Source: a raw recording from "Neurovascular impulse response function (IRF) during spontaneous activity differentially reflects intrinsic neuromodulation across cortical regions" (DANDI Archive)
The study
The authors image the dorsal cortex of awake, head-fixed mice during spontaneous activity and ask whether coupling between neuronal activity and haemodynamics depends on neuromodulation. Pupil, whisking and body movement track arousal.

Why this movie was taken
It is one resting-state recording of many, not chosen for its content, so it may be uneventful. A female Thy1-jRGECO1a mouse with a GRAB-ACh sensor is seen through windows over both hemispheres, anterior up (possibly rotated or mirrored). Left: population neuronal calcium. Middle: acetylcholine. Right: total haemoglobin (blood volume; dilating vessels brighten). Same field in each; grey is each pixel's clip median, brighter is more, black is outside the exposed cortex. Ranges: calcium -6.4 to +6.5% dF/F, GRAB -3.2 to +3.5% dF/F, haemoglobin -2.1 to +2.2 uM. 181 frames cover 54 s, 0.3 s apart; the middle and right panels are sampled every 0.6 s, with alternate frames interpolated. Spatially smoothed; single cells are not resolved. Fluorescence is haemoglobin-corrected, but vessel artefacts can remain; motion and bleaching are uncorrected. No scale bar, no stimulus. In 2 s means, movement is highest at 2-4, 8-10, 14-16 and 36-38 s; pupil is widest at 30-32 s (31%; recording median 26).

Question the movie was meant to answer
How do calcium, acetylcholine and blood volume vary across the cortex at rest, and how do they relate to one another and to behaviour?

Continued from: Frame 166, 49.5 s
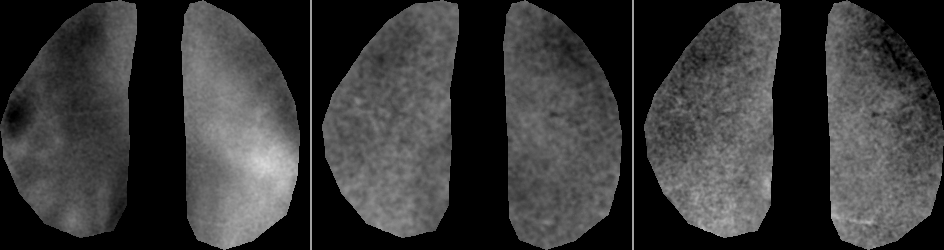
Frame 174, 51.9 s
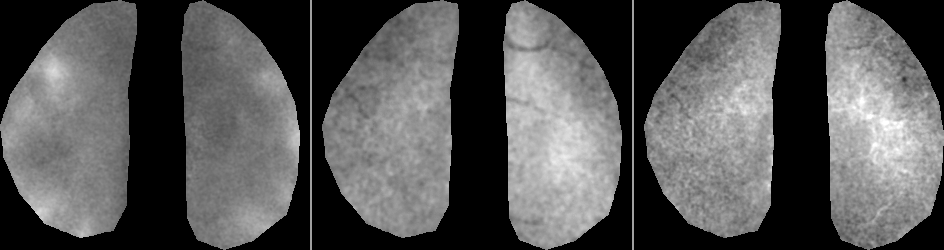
The hemispheric split ends within 0.3 s, and two bilateral pyramidal bursts are followed by rising blood volume. At 49.8 s both anterolateral sectors are deeply low while left-hand posterior cortex is active. By 50.1 s calcium is intense across central and medial cortex in both hemispheres, the widest burst of this interval. It collapses by 50.4 s, leaving the left-hand lateral edge firing beside mirrored central troughs. Central-medial populations are active again by 50.7 s and strongest at 51.0-51.3 s, reaching posterolaterally on the right. Recurrent thalamocortical rebound could drive this alternation.

Haemoglobin begins rising by 51.0 s, 0.9 s after the 50.1 s burst, and by 51.6 s is high on the right along nearly the same oblique band as the second burst, with fine vessels brightening, consistent with arteriole dilation summed over both bursts. The left has risen only to about median, so the response is unequal although the first burst was bilateral.

Acetylcholine stays low through 51.0 s, then is high by 51.6 s, mainly on the right, again after the bursts. The central-lateral GRAB patch overlaps haemoglobin and may be contaminated; the anteromedial rise extends beyond it, favouring release.

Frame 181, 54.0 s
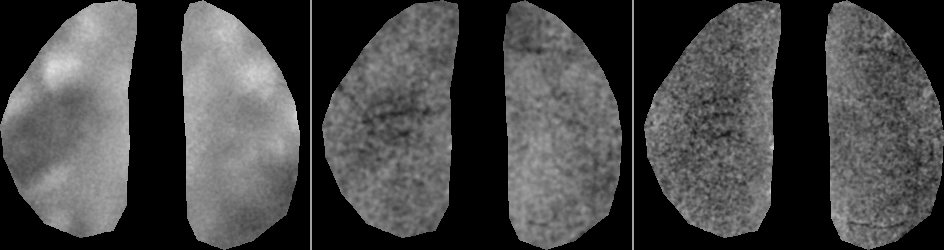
Pyramidal populations end the recording with another sharp, bilateral split, while blood volume and acetylcholine fall. Weak lateral foci at 52.2-52.5 s give way by 52.8-53.1 s to a deep trough in right-hand central-lateral cortex. Calcium is broadly raised at 53.4 s, strongest at the right-hand lateral edge. By 53.7 s both lateral and anterolateral edges fire intensely as posterior cortex, probably visual and retrosplenial, becomes deeply low; by 54.0 s most of that low has recovered. As at 34.5 s, a brief network pause fits.

Blood volume peaks at 52.2 s, highest in right-hand central-lateral cortex, and the left-hand central cortex has now risen too, later than the right. Haemoglobin then falls anteriorly on both sides by 53.4 s, before the split, probably as dilation ends. Any response to the last burst would come after the recording.

Acetylcholine drops on the right by 52.8 s and is slightly below median on both sides by 53.4 s, so intense firing again needs no high cholinergic level. The left-hand central GRAB low overlaps low haemoglobin and dark vessels, suggesting contamination.

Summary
Pyramidal neurons in the resting cortex fire in brief, often mirrored bursts, probably coordinated by callosal and thalamocortical input. Active neurons signal arterioles to dilate, so local blood volume should rise about a second later. Basal forebrain axons release acetylcholine more widely, and the GRAB signal falls as release drops and cholinesterase clears it.

Calcium patterns changed within 0.3 s throughout. The widest bursts came at 11.4, 15.9, 23.1-23.7, 26.1, 29.1, 39.0, 43.5 and 50.1 s. Activity fell almost everywhere at 18.3, 24.0 and 30.6 s, and in medial or posterior cortex at 6.6, 11.1, 13.5, 34.5 and 53.7 s; the hemispheres split at 49.5 s.

Acetylcholine swung over seconds, with highs near 3.0, 8.4-9.0, 15.0, 26.4, 30.0-30.6, 33.6, 37.8, 40.8, 45.0 and 48.0 s. Blood volume rose after many bursts (12.0, 14.4, 24.6, 27.0, 30.0, 40.2, 44.4, 48.6, 51.6 s) but not all.

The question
This movie answers partly. Calcium is regional and fast, acetylcholine broader and slower, and blood volume a mixture of local and global changes. Blood-volume patterns resemble the calcium pattern of 0.9-1.2 s earlier (mean spatial correlation about 0.3, near zero with the order reversed), as expected for local dilation; four other recordings show a similar lagged match. Coupling is still loose: dilation is weak or absent after 8.7 and 15.9 s.

Acetylcholine rises together with medial and posterior calcium (correlation about 0.6 on the right with no lag), although lateral bursts also occur when it is low (42.6, 43.2, 53.7 s). Blood volume is often low about 1.8 s after a cholinergic rise, but this varies between recordings and does not show constriction.

Movement recurs through the clip, and 2 s averages of medial calcium and right-hand acetylcholine both follow it (correlations about 0.5), with pupil weaker (about 0.3 for acetylcholine). Brief facial twitches release cortical acetylcholine in other mice (PMC13251989). Vessel motion, haemoglobin contamination, 0.6 s sampling and one short recording prevent a test of state-dependent coupling.

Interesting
1. Acetylcholine jumps in the same sample as medial calcium (8.4, 11.4, 13.8, 26.4, 39.0 s). Small movements might recruit both through arousal. Optical crosstalk from jRGECO1a, 3-9% of green fluorescence in a similar single-camera system (PMC11177117), seems too small for jumps of 1.5-3%, but a movement artefact remains possible. I am fairly sure of the pattern, unsure of its cause. A ligand-insensitive sensor and faster sampling aligned to twitches would test it.

2. Medial and posterior cortex falls low while lateral or anterolateral cortex fires (6.6, 11.1, 13.5, 34.5, 53.7 s), recovering within about 0.3-0.6 s and sometimes rebounding above median (11.4, 13.8 s). This could be network-wide inhibition or competition between thalamocortical systems. Electrode recordings across these regions, with thalamic silencing, would test it.

3. Acetylcholine rises are larger in the right-hand hemisphere (about 1.8 against 1.0%), but falls are nearly equal, so unequal sensor expression alone does not fit. The excess follows movement and fades within about 0.6 s. It is present in another recording of this mouse but not consistently in three other mice. One-sided release or a one-sided movement artefact could explain it. A ligand-insensitive sensor and bilateral calibration in this animal would separate these.

